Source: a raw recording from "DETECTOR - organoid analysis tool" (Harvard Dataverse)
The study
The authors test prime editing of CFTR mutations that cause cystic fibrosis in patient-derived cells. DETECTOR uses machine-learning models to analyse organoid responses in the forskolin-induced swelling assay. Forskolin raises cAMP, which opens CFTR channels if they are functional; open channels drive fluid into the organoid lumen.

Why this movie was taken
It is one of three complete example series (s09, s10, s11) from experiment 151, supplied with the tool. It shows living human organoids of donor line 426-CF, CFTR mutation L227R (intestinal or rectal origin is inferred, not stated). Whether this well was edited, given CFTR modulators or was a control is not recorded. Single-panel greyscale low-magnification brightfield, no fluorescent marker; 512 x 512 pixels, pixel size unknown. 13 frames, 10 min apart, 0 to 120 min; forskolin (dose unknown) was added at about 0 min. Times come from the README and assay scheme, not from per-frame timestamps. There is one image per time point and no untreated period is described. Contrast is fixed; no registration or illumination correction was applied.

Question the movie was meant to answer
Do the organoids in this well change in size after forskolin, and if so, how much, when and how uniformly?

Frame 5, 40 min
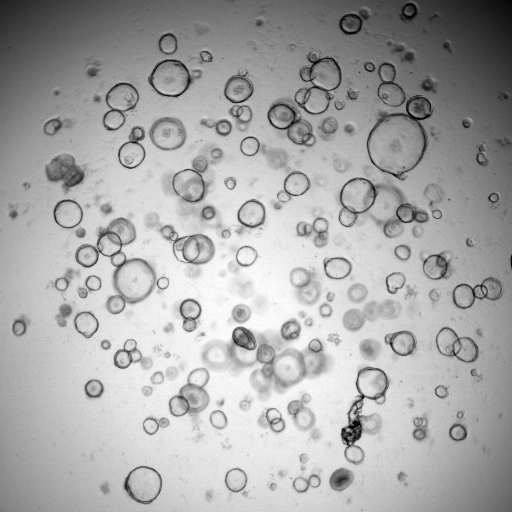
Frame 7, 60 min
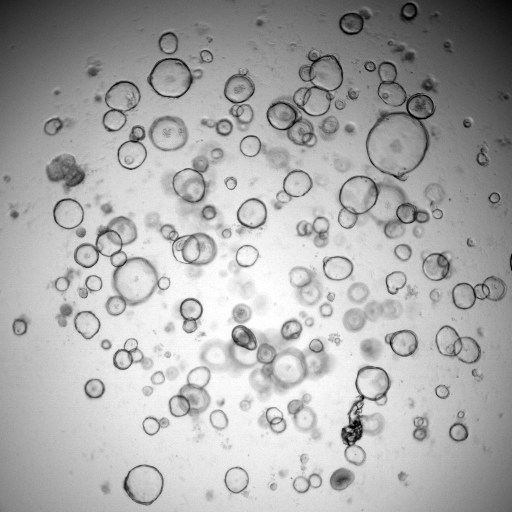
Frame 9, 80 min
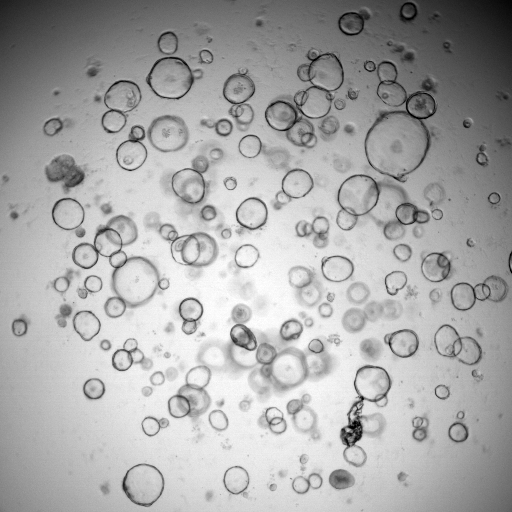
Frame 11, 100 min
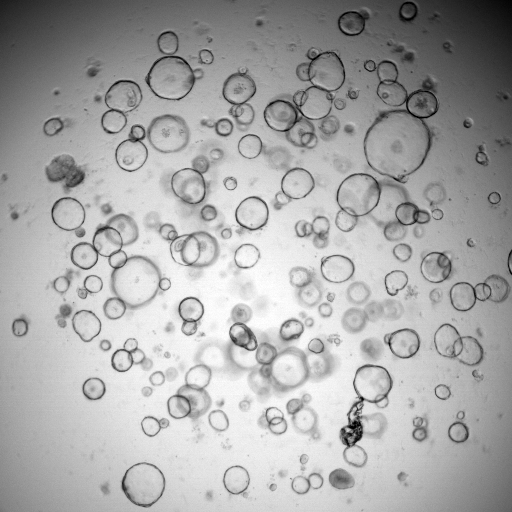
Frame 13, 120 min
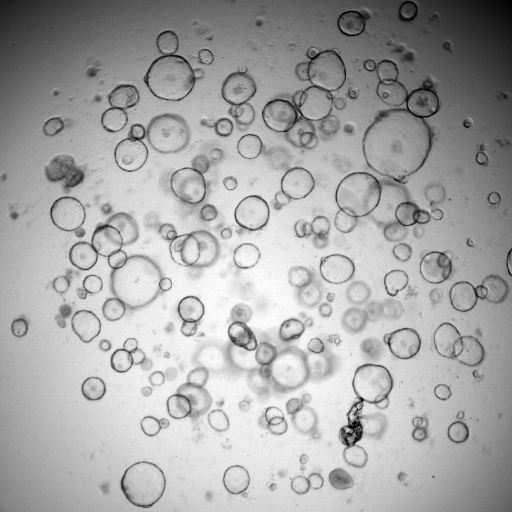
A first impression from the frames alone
One cyst stalls for nearly an hour before it abruptly collapses. This cyst stops growing at about 60 min, holds its size to about 110 min, then loses roughly a quarter to a third of its outlined area by 120 min with a crumpled, thicker wall. The neighbour below keeps filling at first, so a well-wide loss of cAMP stimulus is unlikely. The other three failing cysts grew until they dropped, so there may be two routes to failure: slow leak or balanced absorption followed by rupture, and sudden failure of a sealed wall. The internal material may be shed cells, which could mark an epithelium already losing cells and junction integrity. The stall and collapse are seen; the leak is a guess.

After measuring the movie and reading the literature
One swollen organoid stalls, then suddenly deflates
After forskolin, one fluid-filled organoid stopped enlarging at about 80 minutes and then lost about a third of its outlined area between two images while its neighbours kept growing, but most organoids that stalled in these three wells did not deflate and some deflated without stalling.

What cannot be tested comes first: there is no lumen tracer, viability dye, z-stack or faster imaging, so leak, rupture and pressure are inferences throughout. The test that could be run, whether stalled cysts generally collapse, gave a mixed answer.

Forskolin makes these organoids fill with fluid. The target, one cyst, grew from 372 to 857 px2 by 80 min, held at 820-870 to 110 min, then appeared at 533 px2, creased and dark-walled, at 120 min. The loss is 33-37% of projected area at every tracker setting, about half the volume if spherical. The stall is about 30 min, not nearly an hour, because area rose 12% between 60 and 80 min.

The collapse is local and not made by drift or averaging: the touching cyst and the one below it grew to the last frame and frame shift is small. The stall is less secure. Area is a projection, so growth in depth could hide in it, and the lower edge touches a neighbour. Nor is the stall unique. My first filter made it look so; a looser one finds stalls in 24 of 249 tracks, some of them blurred.

Fluid escaping through a failed seal is the best reading of the collapse. By eye, eight clear drops occur across the three wells, and two of those cysts refilled, as a resealing leak would allow. The target's drop is in the last frame, so its recovery is unknown.

Is a stall a warning? Three of the eight clear drops followed a stall and five did not. In the automatic count, 5 of 24 stalled tracks dropped by more than 15% against 4 of 225 others (p=0.0005), but 19 of 24 did not drop. The rule was set afterwards, p ranges from 0.0005 to 0.05 with quality cuts, drops over 25% give 0.055 to 0.27, and two clear unstalled drops were filtered out. This suggests a link at most. It does not show two routes to failure, since one process with variable leak gives the same mixture. Internal material is not a convincing marker: a growing neighbour has it too. Wall fading was not specific either.

Sudden inflation and collapse is known. PMC7903752 describes and models it as rupture in pancreas-derived organoids, and PMC12807866 shows that opening the barrier collapses lumens. An intestinal paper on inflation and collapse could not be opened, and the source paper could not be read. What is left as possibly new is small: a stall before collapse in some forskolin-treated CF organoids. Luminal dextran at one-minute intervals would decide whether the stall is already a leak.

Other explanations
1. Drift, tilt or focus change. For the collapse, about 3%: neighbours, one in contact, keep size and sharpness. For the stall, growth in z cannot be excluded in one plane.

2. Tracking error. Under 2% for the target. For other tracks it is a serious rival: some 'stalls' are blurred, overlapped or pixel-limited (e.g. main #44, #55, #66), which could inflate the stall-drop association.

3. Well-wide loss of cAMP or osmotic change. Under 3%: median growth stays +15% over 80-110 min.

4. Active contraction or cell death without a breach. About 12-15%; not testable in brightfield.

5. Two distinct failure routes. Weak. Of 8 clear drops, 3 followed a stall (main #83, s10 #57, #62) and 5 did not (main #52, #65, #11, s10 #90, s11 #21). #57 is squeezed beside a dark body and #62 drops only 17%. One process with variable leak gives the same mixture.

6. Luminal debris marks failure. Not supported, not systematically counted: the lower cyst also has internal material and grows to the end; the target's material sits at a lump present at 0 min, so it may be a bud.

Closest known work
Nearest opened: PMC7903752, pancreas and cholangiocarcinoma organoids. An organoid 'inflates and then suddenly collapses to about its initial size before it starts to expand again', modelled as pressure-driven rupture and leakage. Same: sudden deflation, and refilling (seen here in two other cysts). Differs: other tissue, hours to days, no forskolin; the passages read do not isolate a plateau before collapse. Left as new: only the stall before collapse in forskolin-treated CF organoids.

PMC12807866 (opened): opening the barrier with a claudin-binding toxin or capsaicin collapses pancreatic organoid lumens; dextran used. Same: leak can shrink a lumen. Differs: imposed leak.

PMC8419000 (inflation-collapse in intestinal organoids, Tallapragada 2021): could not be opened; known only by title. It may remove some of what is left as new.

PMC10572896 (opened): 'plateau in swelling' there is assay dynamic range. PMC9171199, PMC13763470, PMC8699884 (opened): no match for the words searched.

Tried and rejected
Target 'below all 238 contours': withdrawn as a uniqueness claim; the filter excluded stallers.

Wall fading as predictor: the target's lower-right wall contrast falls from about 80 to 45 in the stall and recovers to 76 after collapse. Over 110 contours the lower quartile of the worst-sector ratio is 0.54, the target's is about 0.55 by that measure, and fading does not track late growth (Spearman 0.14, p=0.15). Rejected.

First automatic drop list: many entries were jumps between overlapping rings; filtered and checked by eye. Not counted as clear: s10 #40, #84, s11 #50, #136, #128, main #44, #125. The association test is automatic, so it includes #44, #84 and #128 and, by its size and seed-frame filters, omits two clear drops without a stall (main #11, s11 #21). Those omissions favour the association. Only 16 of its 27 listed tracks were shown in the montage. Seeds came only from the 60-min frame; stalls near the end had little time to collapse.

